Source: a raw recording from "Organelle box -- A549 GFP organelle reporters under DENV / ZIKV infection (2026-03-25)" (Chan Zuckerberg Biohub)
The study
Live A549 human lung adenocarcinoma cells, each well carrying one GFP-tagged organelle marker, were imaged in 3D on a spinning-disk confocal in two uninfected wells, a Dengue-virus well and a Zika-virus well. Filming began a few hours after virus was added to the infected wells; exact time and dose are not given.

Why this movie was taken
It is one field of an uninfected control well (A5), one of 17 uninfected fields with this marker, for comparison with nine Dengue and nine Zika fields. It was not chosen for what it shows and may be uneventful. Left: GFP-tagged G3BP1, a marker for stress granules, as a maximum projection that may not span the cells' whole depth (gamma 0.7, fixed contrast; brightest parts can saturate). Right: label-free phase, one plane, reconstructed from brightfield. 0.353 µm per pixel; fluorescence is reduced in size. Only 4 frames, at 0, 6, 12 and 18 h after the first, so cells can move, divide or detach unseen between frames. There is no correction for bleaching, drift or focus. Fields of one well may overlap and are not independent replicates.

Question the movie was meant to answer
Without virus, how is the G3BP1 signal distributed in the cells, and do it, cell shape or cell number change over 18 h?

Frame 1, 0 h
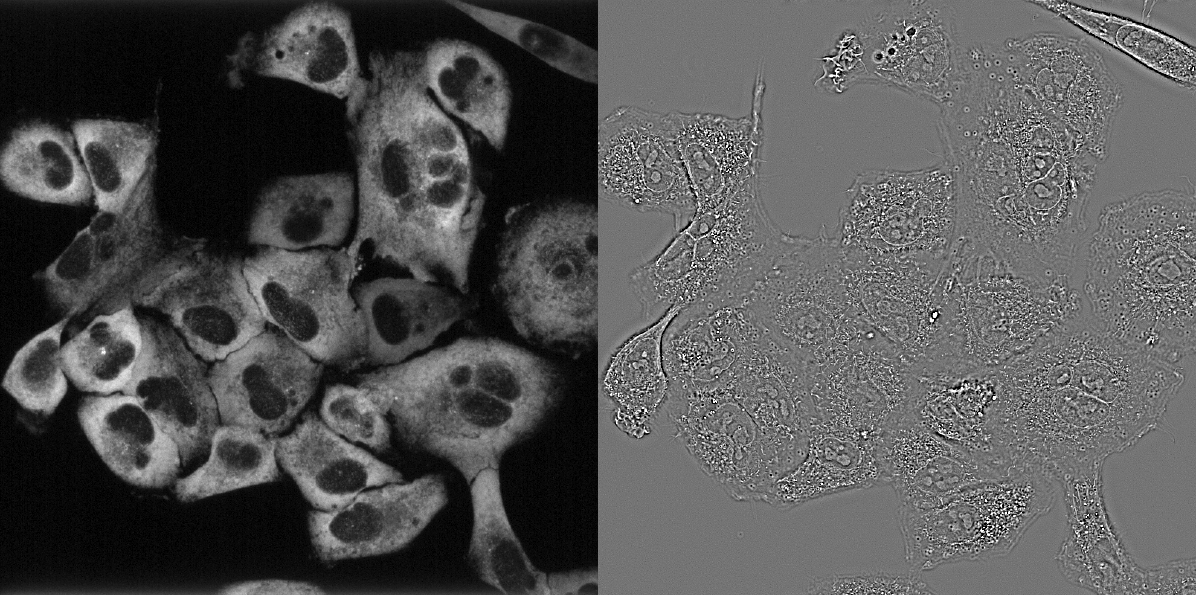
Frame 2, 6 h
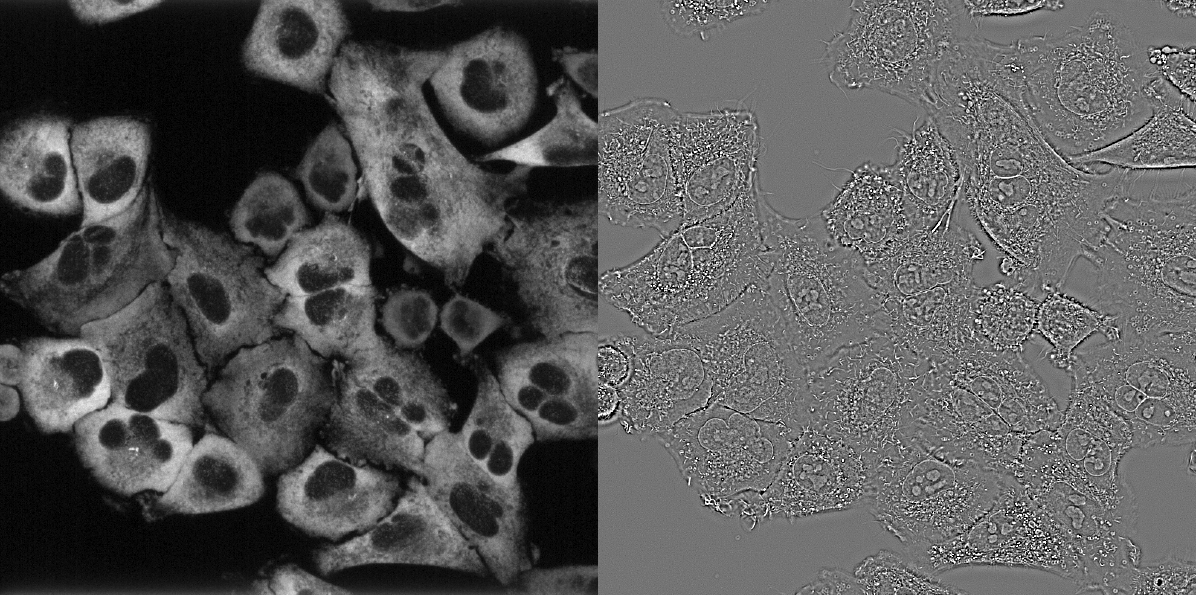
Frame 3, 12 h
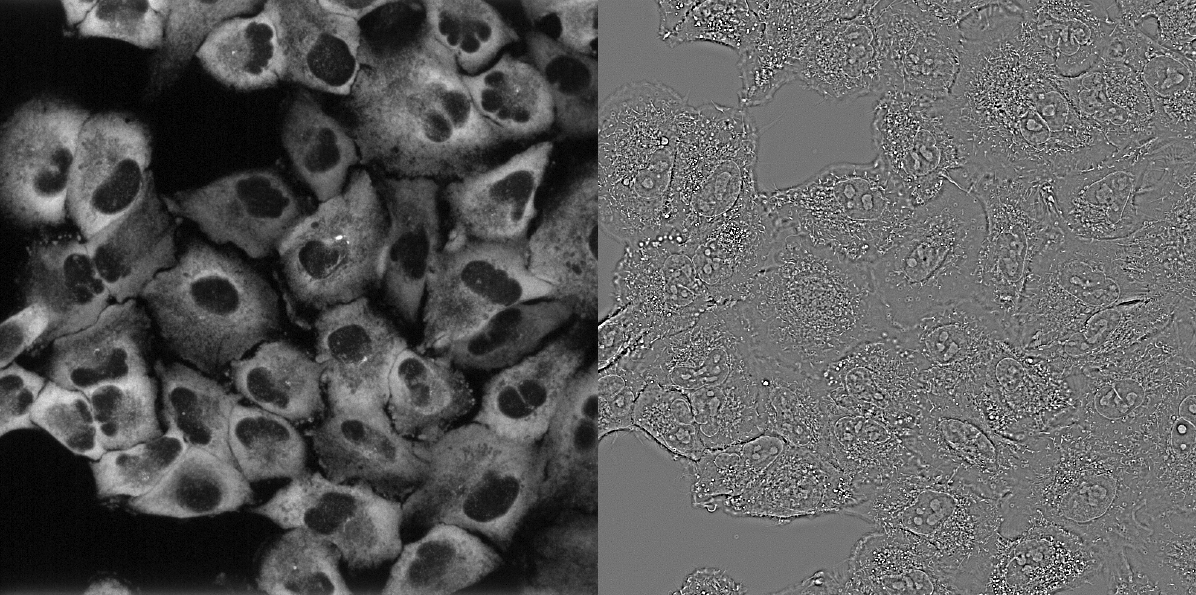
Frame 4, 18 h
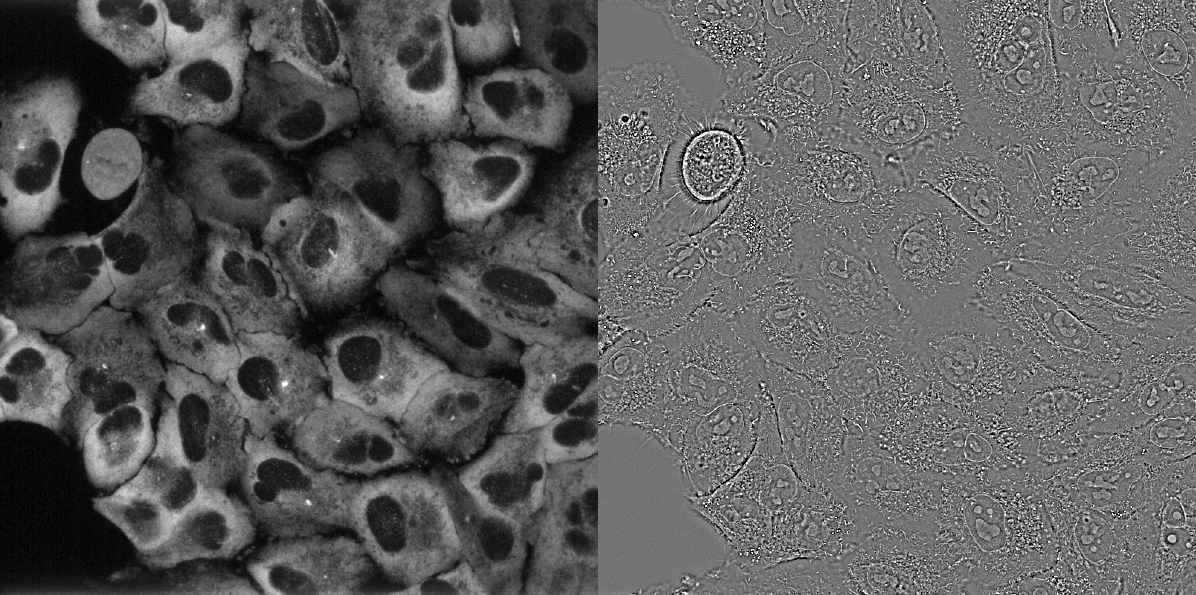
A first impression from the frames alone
Juxtanuclear G3BP1 foci roughly double between 12 and 18 h while cell number stays flat. The notes count about 5, 4, 9 and 19 bright foci in roughly 25, 30, 40 and 40 cell profiles. The last rise therefore cannot come from having more cells. No virus is present and the rest of the G3BP1 stays dispersed. The rise coincides with crowding (cover about 75% to 83%) and with longer culture and imaging. Slow reporter aggregation, mild nutrient or light stress, or lysosomal autofluorescence could each explain it. It sets a drifting baseline for scoring infected fields late in the series. The notes report a similar rise in another field of the same well but little in the second uninfected well, so a well effect is possible.

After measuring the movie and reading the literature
Single G3BP1 spots doubled late in one well
In one uninfected well of lung cancer cells, isolated bright spots of the stress-granule protein G3BP1 went from 14 in about 84 cells at 12 hours to 35 in about 92 cells at 18 hours in two fields, while the one readable field of a second well went from 10 to 8; what the spots are was not tested.

In this uninfected field G3BP1-GFP is diffuse in the cytoplasm and excluded from nuclei while the island fills in. Some cells also carry a small bright focus, often beside the nucleus by eye, occasionally a rod. Do these double between 12 and 18 h?

The tests that would give a cause, namely untagged cells, co-markers, cycloheximide and the 3D stacks, are not available, so cause is untested.

A ring-contrast detector followed by a shuffled, only partly blind, visual sort gave 5, 5, 7 and 15 foci. Cells number about 44 in both late frames, so the reader's direction, timing and flat cell number hold for this field. Yet 7 against 15 is not significant (p = 0.13), and a blurred detector hardly shows it. The second A5 field goes from 7 to 20. Together, 14 foci in about 84 cells become 35 in about 92, ratio 2.3, p = 0.009, assuming independence that overlapping fields may break. The one readable field of the other uninfected well goes from 10 to 8.

A well effect is thus possible but rests on two fields against one. Slow drift is not excluded either: accepted foci per covered area are higher at 18 h than at 0 h in all three fields, with B5 rising earlier (1 to 10 by 12 h). Crowding alone is doubtful, since B5 became as crowded without a late rise.

Could the image processing make it? Sharper focus is not supported, as texture and nuclear-edge gradients hardly change. But a maximum projection that misses part of the cell could let foci enter as cells thicken, and the nucleus/cytoplasm ratio shifted in one A5 field. Fluorescence is also reduced in size. This remains open.

The pattern is informative but limited. At 18 h none of 43 accepted foci is within 23 µm of another, wider than chance in two of six frames tested. Nearness to the nucleus is significant in one of six. Zika and Dengue fields show many clustered foci, though measured on unsorted detections. Published scoring in A549 G3BP1-GFP cells requires three or more foci per cell (PMC12978184), so isolated spots like these would not count as a stress-granule response.

My reading, about 45%, is slow reporter accumulation at roughly one site per cell. Chance, projection depth and autofluorescence remain. No paper accompanies the record. Single perinuclear inclusions are well known as aggresomes. What is left is a modest background count in three of 17 uninfected fields, a caution against scoring single spots.

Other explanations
Chance or scorer bias in small counts, about 20%: main field p = 0.13; A5_6 p = 0.05; sort only partly blind.
Projection depth or focus, about 20%: the maximum projection may not span the cell, so foci could enter the slab as cells crowd and thicken. Sharper focus is not supported: fine texture 0.1004 to 0.1003 (A5_3), 0.0906 to 0.0920 (A5_6); nuclear-edge gradient 0.211 to 0.194 and 0.181 to 0.180. But nucleus/cytoplasm ratio in A5_6 moved 0.263 to 0.299 (A5_3: 0.273 to 0.267), so a slab shift is open, and only the stacks can test it.
Drift with culture age, light or crowding: not excluded. Accepted foci per area are higher at 18 than 0 h in 3 of 3 uninfected fields. Against it for the last interval: B5_3 reached cover 0.86 without more foci, and DENV 6 raw counts fell 13 to 9. It is a possible driver of the best explanation rather than a separate one.
Autofluorescent lysosome or lipofuscin, about 10%: foci do not favour the brightest phase spots (5-11% above the cytoplasmic 90th percentile; 10% expected), but local phase variation is somewhat higher at foci in all three uninfected fields (39.0 vs 34.1, 35.6 vs 29.8, 37.4 vs 32.6), which is mildly for granule-rich cytoplasm. Phase is one plane; untagged cells are needed.
Conventional stress granules, about 5%: isolated foci argue against. The contrast with ZIKV 8 and DENV 4 (77-94% of foci with a neighbour within 15 µm) compares raw detections there with sorted ones here, so it is only indicative; the difference is also plain by eye.

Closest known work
Nearest opened: PMC12978184 (passages), A549 G3BP1-GFP knock-in cells imaged live. Same: cell line and reporter type. Differs: acute chemical stress over minutes; positive means at least three foci at least twice the diffuse background; the passages read do not describe isolated foci in untreated cells over 18 h. What is left as new is only the count of isolated foci over time without stress, in three fields.
PMC8976915 (opened, passages): G3BP1 foci in uninfected bystander cells induced by supernatant of virus-infected cells. Differs: induced, other cells; here the wells are separate.
PMC9033585 (opened, passages): aggresomes at the centrosome after proteasome inhibition. Similar single perinuclear geometry; drug-induced, no G3BP1 in the passages read.
PMC1750924 (not opened, abstract): aggresomes at the microtubule organising centre, inherited by one daughter.
PMC11185092 (opened, searched words not found): G3BP1-GFP colon reporter line.

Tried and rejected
A threshold over a percentile background and a first ring detector mostly caught thin cytoplasm between nuclear lobes and cell edges; not used for counts. The first ring detector at contrast >2.0 gave A5_3 4, 3, 7, 20, A5_6 6, 8, 13, 20 and B5_3 3, 10, 6, 7, the same pattern but uncleaned. Automatic nucleus counts over-segmented gaps. The nuclear-distance test of a check, more favourable to proximity, used masks that included gaps and was replaced by the less favourable a check. The blurred detector, meant as a focus control, hardly showed the main-field rise. Paired spindle-pole foci were looked for and not seen. A check returned nothing; a check hit the movie limit. Not run, no calls left: sorting and counting cells in the virus-exposed fields, nearest-neighbour test on raw uninfected detections, second scorer.
An earlier draft of this report said a general drift was not supported; that was too strong and is withdrawn.

